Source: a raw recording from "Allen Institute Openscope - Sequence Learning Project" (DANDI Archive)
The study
Head-fixed mice on a wheel passively watch three 2 s greyscale natural clips (A, B, C) during two-photon imaging of four visual cortical areas at two depths each. Random-order sessions come before and after training on fixed A-B-C. It asks whether neurons come to predict a learned sequence, and whether this is shared across areas.

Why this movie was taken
One of many recordings, not chosen for its content. Random-order session after three training sessions; awake male 683238, 108 days, Cux2-CreERT2;Camk2a-tTA;Ai93(TITL-GCaMP6f); area AM, 265 µm deep, 57 min in. GCaMP6f in upper-layer excitatory neurons brightens when a cell fires. Left: fluorescence; right: dF/F against each pixel's clip median, 0 (black) to +125% (white). Flickering speckle is noise. Frames about 0.42 s apart (4 averaged), 0-59.32 s; 1.19 µm pixels; smoothed, motion-corrected, cropped, shrunk; may be rotated or mirrored. Averaging blurs fast events; sustained activity can be hidden in dF/F. Running speed 0 throughout. Onsets (s): A 4.8, 8.8, 30.8, 38.9, 46.9, 52.9; B 0.8, 12.8, 14.8, 18.8, 20.8, 24.8, 32.8, 34.9, 36.9, 56.9; C 2.8, 6.8, 10.8, 16.8, 42.9, 44.9, 48.9, 58.9; grey -1.2, 22.8, 26.8, 28.8, 40.9, 50.9, 54.9.

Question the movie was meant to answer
Which cells change brightness, when, and does this relate to the clip or grey screen shown?

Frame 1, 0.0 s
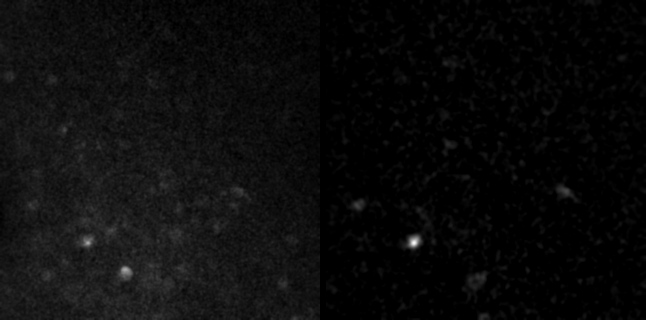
This patch of area AM, a higher visual area in mouse cortex, holds upper-layer excitatory neurons expressing GCaMP6f. When such a cell fires, voltage-gated channels admit calcium, which binds the sensor and brightens it; the signal rises within tens to hundreds of milliseconds and decays over roughly a second or less after a short burst. AM neurons pool input from primary visual cortex and other areas, and in other work their firing also varies with arousal and movement. Here the mouse stays still, and the experiment asks which cells respond to clips A, B and C in random order after training on A-B-C.

The population is now mostly quiet, 1.2 s into a grey screen. One neuron is strongly active, its soma far above its own clip median, while a few others are only weakly raised, one of them as a faint ring, as expected for a sensor kept out of the nucleus. Its firing could be spontaneous, a response to screen change, or the tail of activity begun before the movie; one frame cannot separate these. A nearby soma is the brightest in raw fluorescence yet absent from dF/F, because it sits about a fifth below its own clip median. High expression or high resting calcium could make it bright; heavy firing at this moment is unlikely.

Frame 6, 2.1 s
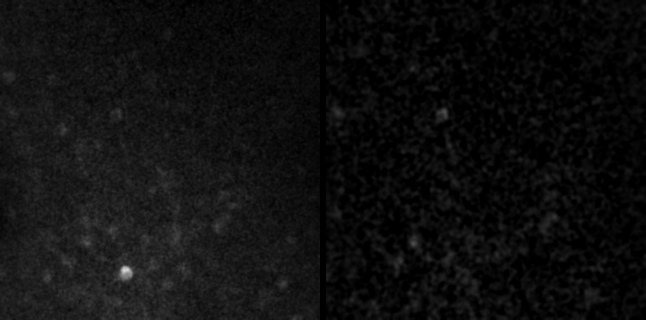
The strongly active neuron stops its burst and clears its calcium. Its dF/F is already falling at 0.4 s, in grey, and is near baseline by 1.3 s, so clip B, starting at 0.8 s, did not trigger the decline. This fits extrusion and buffering of calcium plus GCaMP6f unbinding after firing stops. Its slight rise at 2.1 s is too weak to call a second event.

The neuron with the brightest soma is now starting to fire. Its raw signal jumps by about 30% between 1.7 and 2.1 s, some 1.3 s into B. The dF/F panel barely shows this, because the cell began well below its own clip median and has only just reached it. A different cell becomes weakly raised at 1.3 and 1.7 s, and another faint soma, far from the two bright ones, appears at 2.1 s in both raw signal and dF/F. These may be sparse visual responses, but one presentation cannot show preference for B. The background also lifts across the field after onset. Stray screen light reaching the detector could do this as well as neuropil, so it is not evidence of population firing.

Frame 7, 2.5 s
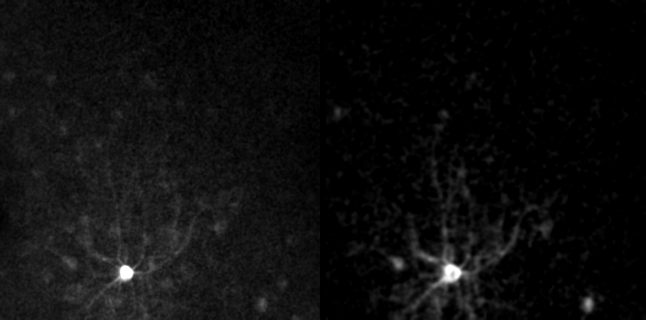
The neuron with the brightest soma has fired a strong burst. Its soma, already climbing at 2.1 s, now reaches the top of the dF/F range, and its dendrites stand out for the first time as branching, tapering processes. Back-propagating action potentials probably opened dendritic calcium channels, perhaps helped by synaptic input. The soma began to rise a frame before the branches were clear, which fits spiking that spread outward, although the four-frame average blurs fast order. This large rise shows that its sensor was not saturated at rest, making high expression a likelier reason for its brightness than continuous heavy firing.

Two other somata brighten as well, a distant one strongly and a nearer one moderately, while the faint cell of 2.1 s fades. All this comes late in clip B and before C begins at 2.8 s, so C cannot be the trigger. A late feature of B, anticipation of C or spontaneous firing all remain possible; later B presentations can test this. The diffuse background subsides with B still on. Light leaking from the screen would follow the clip's changing brightness, so this fall does not argue against a leak.

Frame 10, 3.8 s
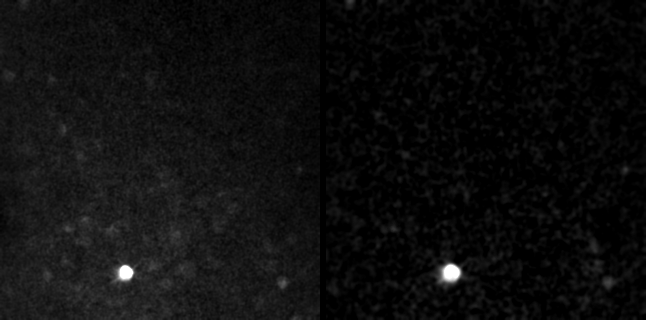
The brightest neuron's dendrites clear their calcium well before its soma does. The branches are still lit at 2.9 s, fade to their proximal stretches by 3.4 s and are nearly gone by 3.8 s, while the soma stays at the dF/F ceiling. Thin processes have more membrane per volume, so pumps and exchangers empty them sooner; in cortical slices, thin dendrites clear single-spike calcium signals in about 0.2 s (PMC2034355). Continued firing would probably have kept the dendrites lit, so the burst has likely ended, though a clipped display could hide somatic decay.

At 2.5 s the soma's centre looked slightly dimmer in dF/F than its rim, then filled by 2.9 s. Late entry of calcium into a nucleus containing sensor could do this, but the difference is small, and a higher clip median at the centre would give the same look, so the order is not established.

The other two cells active at 2.5 s fade. A distant soma and one near the bright cell rise at 2.9 s, then wane under clip C. Since that frame straddles C's onset, C cannot be assigned as their trigger.

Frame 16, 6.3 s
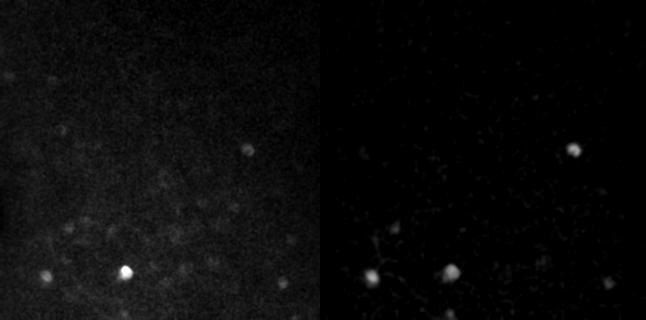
The active group turns over as clip C gives way to A. Midway through C, a neuron far from the brightest one fires a strong burst: weakly raised at 3.8 s, it reaches the dF/F ceiling at 4.2 s with processes radiating from its soma. These have largely dimmed by 4.6 s while the soma outlasts them, so the faster dendritic clearance seen earlier holds in a second cell. Another neuron also rises during C, stays bright past A's onset at 4.8 s, then wanes, so A did not start it.

The brightest neuron now declines steadily from the ceiling but remains well raised at 6.3 s, supporting a finished burst with slow somatic recovery.

About 1.1 to 1.5 s into A, new somata light up: one distant, with a horseshoe-shaped rim consistent with sensor-poor nucleus, one beside the brightest cell's side of the field, and a weaker one below it. This lag fits a later feature of A rather than its onset, but spontaneous firing remains possible until A repeats at 8.8 s.

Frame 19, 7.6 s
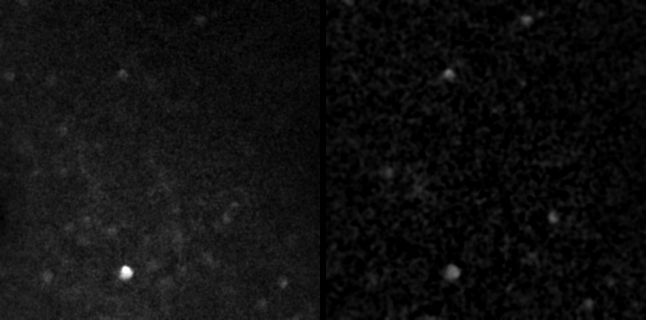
The active group turns over again as A gives way to C at 6.8 s. The horseshoe-rimmed neuron loses most of its dF/F between 6.3 and 6.7 s and is gone by 7.2 s, so its firing probably stopped before C could have acted. The cell beside the brightest neuron also clears, over about a second. The brightest neuron, by contrast, keeps dimming only gradually, from about 57% to 40% dF/F, supporting unusually slow calcium or sensor recovery in that cell.

Two other neurons, just detectable at 6.7 s, peak at 7.2 s and are waning by 7.6 s, as expected for brief bursts. Their peaks fit an early response to C, but their first rise falls in a frame that may straddle the onset. A third, weaker soma emerges at 7.2 s and strengthens by 7.6 s, clearly within C. The next C, at 10.8 s, can test all three.

A diffuse lift also develops during C. It is about as large where the tissue is dim as where it is bright, which stray screen light explains better than neuropil, whose signal should scale with the tissue.

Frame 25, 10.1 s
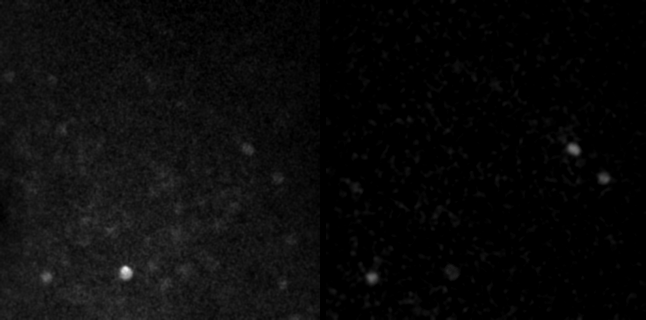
Clip A recruits the same neurons a second time, at the same point in the clip, which is the first repeated stimulus-timed response here. The horseshoe-rimmed neuron, bright 1.5 s into the first A, is lit again by 10.1 s, 1.3 s into this one, and so is the soma on the far side of the brightest neuron. Before them, a distant neighbour jumps from undetectable at 9.3 s to bright at 9.7 s, then dims, as expected for a short burst. A feature late in A probably drives the returning pair; two trials cannot yet exclude coincidence.

As C ends, two of the early C responders drop to background by 8.0 s, though one briefly rises again, weakly, at 8.4 s. A neuron near the brightest one starts rising about 1.2 s into C, stays high from 8.4 to 8.8 s, then clears by 10.1 s. A cannot have started it; a late C feature or spontaneous firing could. The diffuse lift mostly collapses by 8.0 s with C still playing, as it would if stray light followed the clip's brightness.

The brightest neuron is finally near its clip median, some 7.5 s after its burst, but still well above the level it started from.

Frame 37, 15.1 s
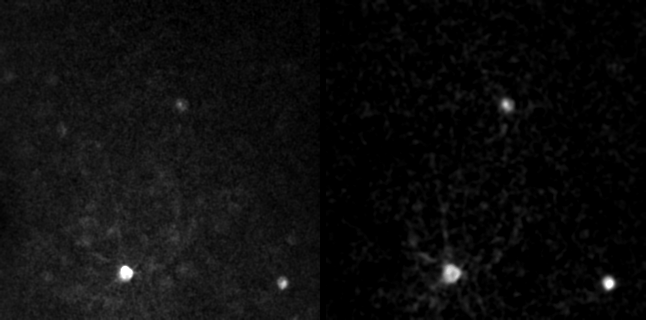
The population falls nearly silent late in clip C, then two neurons fire strong bursts around the two B presentations. Early in C, two of the three cells that responded to the previous C return, peaking about 0.6 s in at 11.4 s and persisting weakly at 11.8 s, so an early C feature may drive them; the third does not return. Almost nothing remains by 12.6 s.

The brightest neuron shows a brief, weak rise at 13.0 s, about a quarter above the preceding frame and without lit dendrites. It falls too close to B's onset at 12.8 s to assign, but this cell clearly does not fire only late in B. During the same B, a neuron far across the field rises from faint at 13.5 s to the dF/F ceiling by 13.9 s, with processes lit. By 15.1 s only its soma remains bright, again showing faster clearance in thin processes.

The brightest neuron climbs weakly at 14.3 and 14.7 s and by 15.1 s has burst, with branching dendrites lit. The climb suggests that this burst began at the end of the first B, although the second starts at 14.8 s and could have driven its main part.

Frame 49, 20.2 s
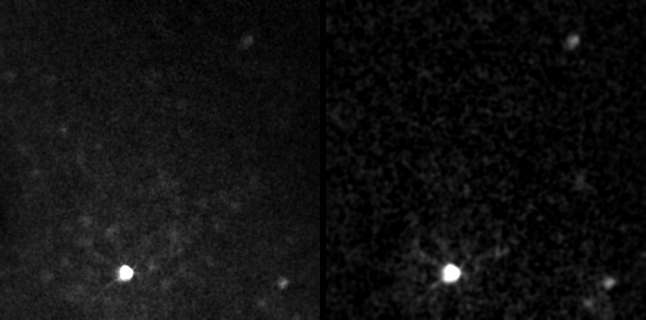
The brightest neuron now looks tuned to a late part of clip B. Its calcium ebbs by 16.0 s with the dendrites dark; at 16.4 s the soma hits the dF/F ceiling and a branching arbor relights, so it fired afresh about 1.6 s into the second B. The branches are already fading at 16.8 s as C begins. Through C it only decays, its soma centre outlasting the rim, as slow calcium in a sensor-filled nucleus would. It bursts again by 20.2 s, 1.4 s into the next B. All four B presentations so far have been followed by a strong burst near this phase, and none has arisen within A or C, although the weak rise at 13.0 s shows that some firing falls elsewhere. This makes the 15.1 s burst likelier a late response to the first B than an onset response to the second. Expectation of C, learned in training, remains possible, but a visual feature is simpler.

The other cells are less consistent. A close neighbour and a distant soma are active during the second B but not at 20.2 s, while the distant cell that was strongest at 15.1 s clears during C and rises again, more weakly, in this B. Otherwise C leaves the population nearly silent, suggesting sparse, clip-dependent drive.

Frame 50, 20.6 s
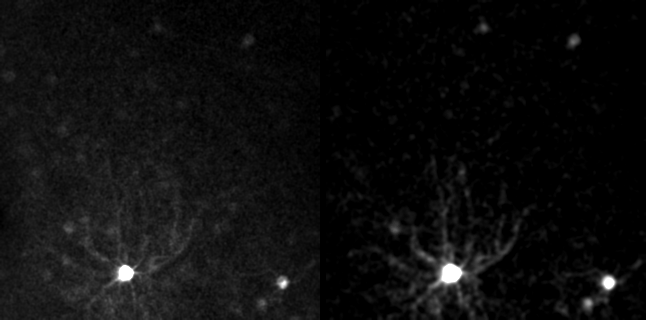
The brightest neuron's late-B burst intensifies: between 20.2 and 20.6 s its dendrites go from faint stubs to a wide branching arbor while the soma stays at the dF/F ceiling. The soma was bright before most branches, which fits continued spiking driving back-propagating action potentials. The fainter outer branches could mean weaker propagation, but also less sensor or branches leaving the focal plane. At about 1.8 s into B, this matches the phase of the first burst at 2.5 s, which strengthens the late-B reading. Clip B restarts only at 20.8 s, so the new presentation is an unlikely trigger.

A second neuron, well off to one side, jumps from moderate to the ceiling and lights its own processes, so it has fired strongly too. Weaker somata appear beside the brightest neuron and far from it, while another distant one barely changes. Only these few cells brighten. The diffuse signal falls instead, as it did late in the first B, but by about as much in dim tissue as in bright, so it probably tracks screen light and says little about the rest of the population.

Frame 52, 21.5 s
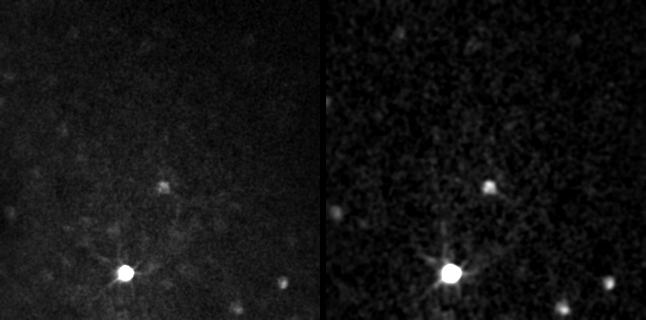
The brightest neuron's burst peaks across the restart of clip B at 20.8 s, then winds down as a different set of neurons takes over. Its arbor is slightly brighter at 21.0 s than at 20.6 s, so firing carried on to about the end of the previous B, and has shrunk to proximal stubs by 21.5 s, while its soma stays at the dF/F ceiling. This repeats the clearance after its first burst, so strong firing has probably stopped; early B does not appear to sustain it. The strongly firing neuron off to one side has lost its processes by 21.0 s and its soma is dimming by 21.5 s, while its weaker neighbour and the distant somata active at 20.6 s fade.

A soma near the brightest cell's arbor, undetectable at 21.0 s, is bright by 21.5 s, so it fired early in B. Another near the side neuron and a weaker one at the field's opposite edge emerge at 21.0 s, too close to onset to assign to B. The diffuse signal rises again, as after the first B onset, in dim and bright tissue alike, as expected if stray light follows the clip.

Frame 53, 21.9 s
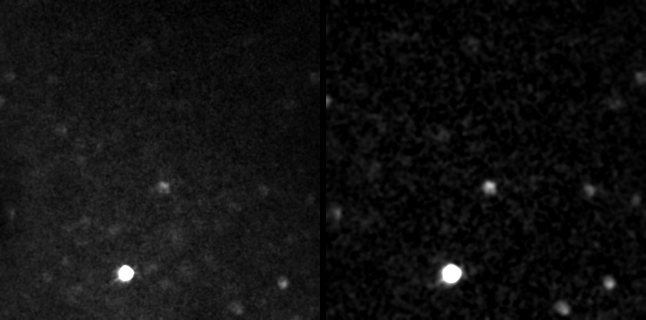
The brightest neuron finishes clearing calcium from its dendrites about 1.1 s into B, while its soma stays at the dF/F ceiling. The proximal stubs still lit at 21.5 s are now almost gone, so early B probably has not driven it to fire strongly again; clipping hides any decay in the soma. Dark branches also set up a clean test, because a new burst late in this B should relight them.

Elsewhere B continues to recruit a few cells in turn. The neuron that fired early in B dims only slightly, so its burst has probably peaked. A soma across the field from it, undetectable at 21.5 s, is now moderately raised, and two weaker ones appear toward that same edge. These cells rose well inside B, as a response to a later clip feature would, though spontaneous firing remains possible. The side neuron and its neighbour keep fading, consistent with calcium clearance after their earlier activity.

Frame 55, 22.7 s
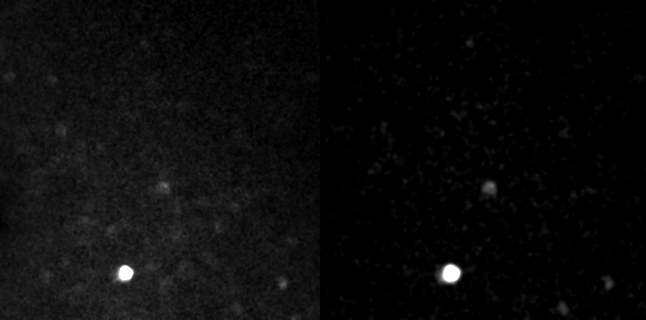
The brightest neuron shows no new late-B burst by 22.7 s, about 1.9 s into this presentation. Its dendrites stay dark, with only a faint stub beside the soma, whereas the previous B had relit a broad arbor by 1.8 s. The soma remains at the dF/F ceiling, probably because its calcium clears slowly. This weakens the reading that late B reliably drives a burst: tuning may hold while responses vary from trial to trial. Adaptation to repeated B is possible, but the earlier back-to-back pair did evoke a second burst. A delayed burst could still come near grey onset at 22.8 s.

The rest of the B-recruited group winds down. The two neurons far to one side dim steadily and the cell at the opposite edge is lost, as expected when firing stops. The soma near the brightest cell's arbor falls by 22.3 s, then recovers slightly, too little to call a new burst. The diffuse signal drops again late in B even without the brightest neuron's burst, as it would if it followed the clip's brightness; it cannot be read as a fall in population firing.

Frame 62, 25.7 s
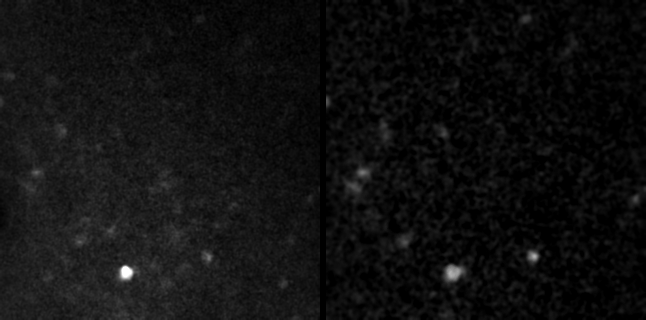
The brightest neuron recovers without firing another strong burst, so the delayed burst considered at grey onset did not come. Its dendrites stay dark while its soma falls smoothly from the dF/F ceiling to a moderate level by 25.7 s, over 4 s after its arbor cleared. This confirms that the previous B was a miss, and the late phase of the B starting at 24.8 s is the next test. The soma's centre again fades later than its rim, as slow clearance from a sensor-filled nucleus would produce.

The grey screen does not silence AM. A neuron beside the brightest one and another at the near edge of the field emerge at 23.1 s and strengthen by 23.6 s, and a distant soma joins by 24.4 s. Clip offset may drive them, but spontaneous firing is also possible. All three are raised before B and then fade or persist, so B did not start them.

By 25.7 s, under 1 s into B, two neighbouring somata and a fainter third appear, probably as early B responses. The diffuse signal lifts again in B and had also stepped up when grey replaced the late, dim part of the clip; stray screen light would do both.

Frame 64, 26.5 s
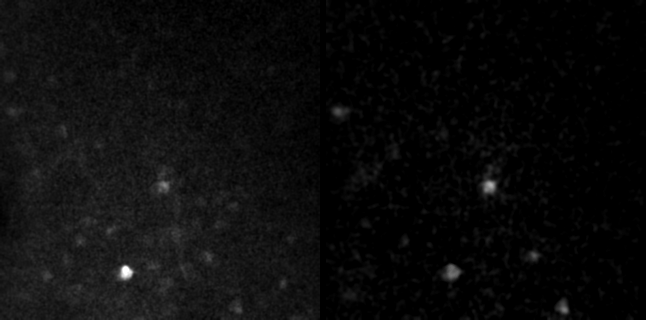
Clip B now recruits a late set of neurons, but the brightest neuron is not among them so far. About 1.7 s into this B its dendrites are still dark and its soma has dimmed slightly further, so a second consecutive miss looks likely; earlier bursts were usually visible by 1.4 to 1.7 s, but one came at the very end of B, so a late one is not excluded. With its soma now well below the dF/F ceiling, clipping cannot be hiding a large new burst.

The early-B pair fades by 26.1 s, and the third, fainter soma peaks then and is almost gone by 26.5 s, as expected after only a few spikes. The mid-field neuron that fired early in the B starting at 20.8 s jumps from undetectable at 26.1 s to bright at 26.5 s, now late in the clip, so a single feature of B does not explain both bursts. A near-edge soma that was also active with it before strengthens from a faint trace, and another cell lights up far across the field. Spontaneous firing or shared input remains possible. The neuron active since grey keeps clearing. The diffuse signal again falls late in B, probably with screen brightness.

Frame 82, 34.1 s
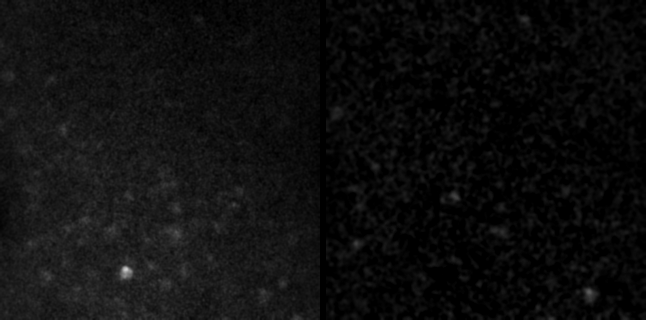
Neurons keep firing through grey, and clip A again recruits its own cells, while the brightest neuron clears without a strong burst. The B ending at 26.8 s was its second consecutive miss. Its dendrites stay dark, and its soma passes its clip median by 29.4 to 30.3 s. From 31.1 to 32.0 s, starting early in A, the soma rises by about a third without lit dendrites, so it probably fired a few spikes outside B. At 34.1 s it is quiet.

The mid-field neuron hits the dF/F ceiling at 26.9 s, fades by 28.2 s, then fires again by 28.6 s. That precedes the second grey onset at 28.8 s, and grey follows grey, so no screen change drove it. A neighbour joins at 29.4 s and outlasts it.

During A, the two neurons that fired in sequence at 9.7 and 10.1 s do so again, one faintly from 31.6 s and the horseshoe-rimmed one by 32.0 to 32.4 s. Their lags of about 0.8 and 1.2 to 1.6 s match the second A, so late features of A probably drive them. Another mid-field soma is bright from 32.0 s. A further neuron fires strongly by 32.8 s with thin processes lit, too close to B's onset to assign, and has cleared by 34.1 s.

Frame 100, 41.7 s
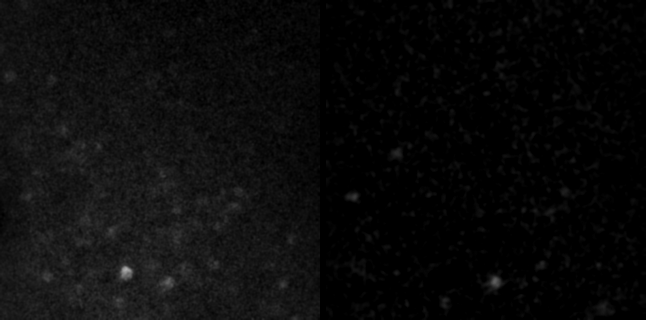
The brightest neuron misses two more B clips, then responds weakly at the end of the third. It stays flat through the B clips starting at 32.8 and 34.9 s, making four misses in a row. From 38.3 s, 1.4 s into the third B, its soma begins to climb; it peaks at 39.1 s about half above its resting level and is nearly back by 40.4 s, with hardly any dendritic signal. The dF/F panel understates this because its clip median is high. Most of the rise spans A's onset at 38.9 s, but the start precedes it, so late B remains a plausible but unreliable drive; excitability, state or adaptation could gate it.

Other neurons take turns. One of two adjacent cells fires from 35.8 s in the second B; its partner rises at 36.6 s and overtakes it by 37.0 s, as the third B starts. A distant neuron rises in the third B and peaks at 39.1 s, so A did not start it.

By 1.5 s into A, two cells close to the brightest and one far away are active, and the horseshoe-rimmed A neuron is detectable only faintly, so its response has shrunk. In grey, one of the close pair outlasts the others. The diffuse signal falls late in both clips, probably with screen brightness.

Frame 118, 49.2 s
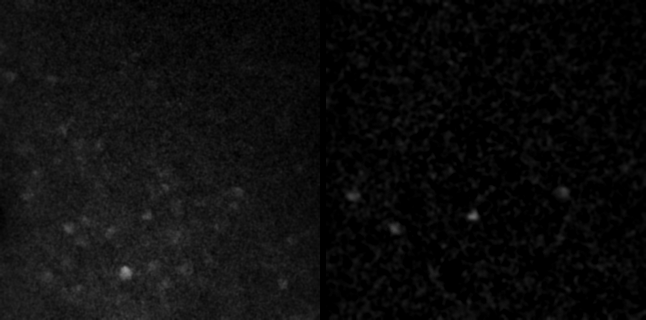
One neuron now fires strongly in both of two consecutive C clips, making it a candidate for a C-driven response. It is level with its median at C onset (42.9 s), strongly raised by 43.3 s and near the dF/F ceiling by 43.8 s. It sags to moderate about 0.5 s into the second C, then reaches the ceiling again by 46.3 s. Because its calcium fell in between, the second peak needs fresh spikes, but it comes 1.4 s into C, about half a second later than the first. The same cell was bright at 37.0 s, at the start of a B, and AM was nearly silent late in the C that began at 10.8 s. The response is therefore neither selective nor reliable; the C starting at 48.9 s is the next test. A corner soma shows the steadier timing, peaking about 0.9 s into both C clips.

During A, the short-latency A neuron fires again by 48.0 s, 1.1 s in, and the horseshoe-rimmed one appears as a faint ring at 48.4 s. Another distant neuron is active with them, and both stronger cells are gone by 49.2 s, while a mid-field cell strengthens. The brightest neuron has now returned to the low level it held at the start, with no B to test it.

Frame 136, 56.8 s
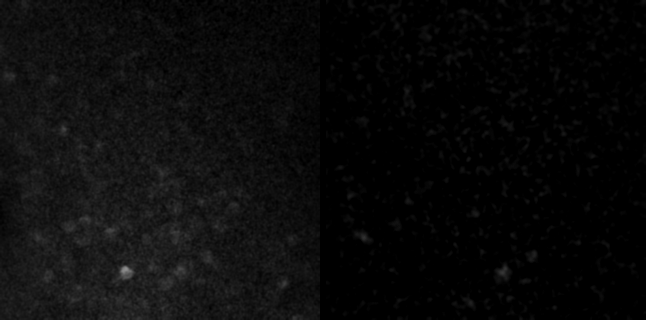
A neuron still weakly raised at 49.2 s, probably the candidate for a C-driven response, now proves less selective than it looked. It is strongly raised at 50.5 s, about 1.6 s into a third C, and has ebbed by 51.7 s in grey. It then fires afresh: it is already climbing at 52.6 s, before A begins at 52.9 s, and strong by 53.0 s. It is brighter still at 53.9 to 54.3 s, then falls by 55.5 s and is gone by 56.8 s. Late C may excite it, but spontaneous or state-dependent bursts explain the rest more simply.

Clip A, in contrast, recruits its cells in their usual order. One neuron is lit at 53.4 s, 0.5 s in, as it was weakly at 31.1 s; the next fires at 53.9 s, 1.0 s in, as at 9.7, 31.6 and 48.0 s; the horseshoe-rimmed one appears only faintly at 54.3 s. Their fixed lags make these the best evidence so far that clip content drives AM neurons here.

Grey again recruits other cells: the upper neuron, bright in late C, has nearly cleared by 51.7 s, when a close neighbour of the candidate and a near-edge soma are active. Another soma rises in late A and is bright at 55.5 s. The brightest neuron stays low as B approaches.

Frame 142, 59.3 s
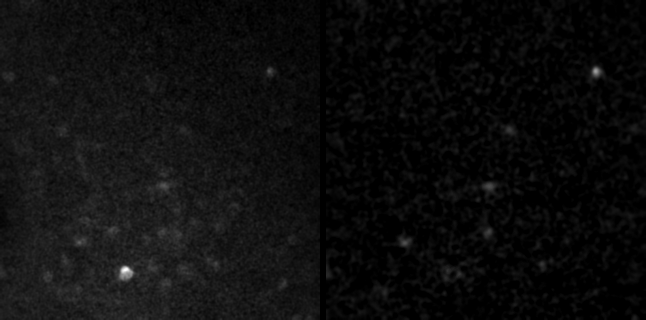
The brightest neuron fires again late in clip B, after four misses and one weak response. By 58.5 s, 1.6 s into B, its raw soma has jumped by nearly half and a branching arbor appears faintly in dF/F; by 58.9 s the branches have shrunk and by 59.3 s the soma has eased slightly. The response stays far below the dF/F ceiling, so this was probably a smaller burst, about as large in the soma as the rise at 39.1 s but with clearer dendrites. Its centre and rim brighten by nearly the same fraction in raw signal, so the hollow rim in dF/F reflects the centre's higher clip median and does not show calcium failing to reach the nucleus. Late B looks like an effective but unreliable drive. Recovery from adaptation over nearly 18 s without B could explain the return, as could a change in state.

A neighbouring neuron is bright from 57.2 to 58.1 s, then fades. A distant corner neuron appears at 58.5 s and peaks at 58.9 s, so C did not start it, while a mid-field cell weakly active early in B rises again. The diffuse signal is low late in B and lifts as C begins, probably with screen brightness.

